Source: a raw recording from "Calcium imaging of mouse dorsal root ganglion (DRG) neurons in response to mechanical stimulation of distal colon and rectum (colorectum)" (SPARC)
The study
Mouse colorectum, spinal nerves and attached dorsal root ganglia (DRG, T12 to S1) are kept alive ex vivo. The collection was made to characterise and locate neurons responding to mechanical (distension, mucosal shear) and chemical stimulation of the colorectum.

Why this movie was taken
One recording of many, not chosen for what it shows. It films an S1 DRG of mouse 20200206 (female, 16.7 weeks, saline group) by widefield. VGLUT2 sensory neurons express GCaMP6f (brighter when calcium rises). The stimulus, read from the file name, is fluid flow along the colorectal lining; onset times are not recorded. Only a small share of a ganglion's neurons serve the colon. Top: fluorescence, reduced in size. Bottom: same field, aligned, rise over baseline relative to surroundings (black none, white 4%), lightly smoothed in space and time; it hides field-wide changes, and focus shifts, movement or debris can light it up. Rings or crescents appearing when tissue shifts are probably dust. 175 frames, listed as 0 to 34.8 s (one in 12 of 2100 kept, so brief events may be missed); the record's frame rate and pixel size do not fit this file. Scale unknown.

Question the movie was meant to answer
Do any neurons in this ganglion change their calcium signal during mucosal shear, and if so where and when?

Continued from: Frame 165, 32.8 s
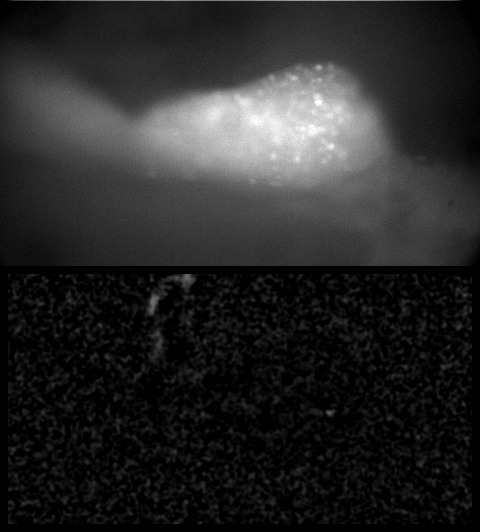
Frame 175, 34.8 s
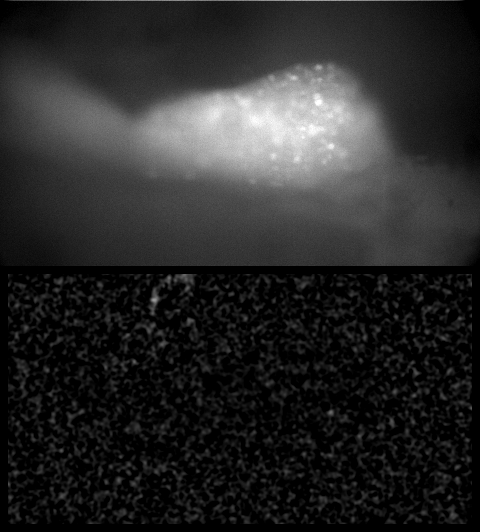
The ganglion ends the recording nearly quiet, with only the weak site in the soma cluster still holding a small signal. That soma dims slightly around 33.2–33.4 s, becomes clearer again by 33.8–34.2 s, and is still present at about 1% at the end, when the whole map is noisier. Low-rate firing, with calcium entry roughly balancing removal, could hold such a level, as could a slow change in resting calcium. It persists while the dust outside weakens and re-forms and the ganglion stays still, so movement is unlikely. A blurred brightening at the upper margin at 34.4 s is too brief to count as renewed firing.

Across the movie, a handful of neurons changed their calcium, most strongly and most nearly together from about 6 to 12 s, then in staggered, weaker bursts. That early episode began within half a second of the ganglion's small shift at 5.8 s, and the shift reversed after 27.4 s. It is the best candidate for a shear response, because the same sites rise just after a similar shift in other recordings of this ganglion. Flow onset itself is unrecorded, and cells active before 5.8 s show that some firing was spontaneous or had another cause.

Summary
A DRG neuron's soma lies beside its signalling route from periphery to spinal cord. Spikes that invade it open voltage-gated calcium channels; GCaMP6f brightens, then fades as pumps and buffers clear the calcium. Here about eight compact somata in the S1 ganglion changed their calcium, while sixty-one other resting somata measured stayed within about 1%. Two cells in the soma cluster were already firing from 0 to 6 s. At 5.8 s the whole ganglion shifted slightly, and from 6.0–6.2 s several cells rose together. The upper-margin neuron led, reaching about 10% in the fluorescence at 8.4 s and almost gone by 13.6 s; the inner-edge cell held about 3% until 12.6 s. The two early cells fired again in the same places, the broad-end one peaking at 8.4 and 13–14 s. A smaller upper-margin neuron, weakly active from 6 s, was strongest at 14–18 s and fired intermittently to about 26 s. The strongest responder fired weakly again at 23–28 s. The ganglion shifted back at 27.4–28.0 s, and one faint site remained at the end. Durations are uncertain: earlier work with this preparation recorded 100 frames per second (PMC6513768), and if that holds here all times are about 1.7 times too long.

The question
Yes, some neurons changed their calcium: compact signals at fixed places along the upper margin, in the ganglion's middle and within the soma cluster. The clearest frames are 6.2–11 s (see 7.4 s), 13.2–14 s (see 13.6 s) and 16–18 s. Movement cannot explain them, since other somata hardly changed. A link to flow is likely but not proven. In two other shear recordings of this ganglion the tissue makes a similar small shift near 5–6 s and moves back by about 28 s, and the upper-margin and inner-edge sites rise within about a second of it. The shift is probably flow starting and stopping, but nothing records it, and there is no flow-free control. The strongest responses fade while the ganglion is still displaced, which would suit adaptation. The cells already active before 5.8 s, the blurred central patch and the late weak spots remain doubtful as shear responses.

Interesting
1. The strongest responder lies outside the crowd of bright resting somata and rests only about 5% brighter than its surroundings. Low resting calcium, little indicator or depth could each explain this, so bright dots may be a poor guide to responders. The position is certain, the cause is not. Confocal imaging and a saturating potassium stimulus would test it.

2. The same upper-margin and inner-edge sites also rise in a recording that is probably graded distension, the inner-edge cell four times. An earlier survey found no S1 afferents responding to both shear and distension (PMC6513768). These cells may be such afferents, or flow may also raise pressure in the colorectum. I am fairly sure of the overlap, not of the class. Time-stamped flow with pressure recording would separate the two.

3. The two touching broad-end signals are probably two neurons. The broad-end cell fires in separate bursts lasting a second or more, while its partner, on a bright resting soma, changes slowly and is raised alone at the end. My confidence is moderate. A calcium-insensitive reference dye would exclude focus change, and nerve block would show whether the slow signal needs spikes.

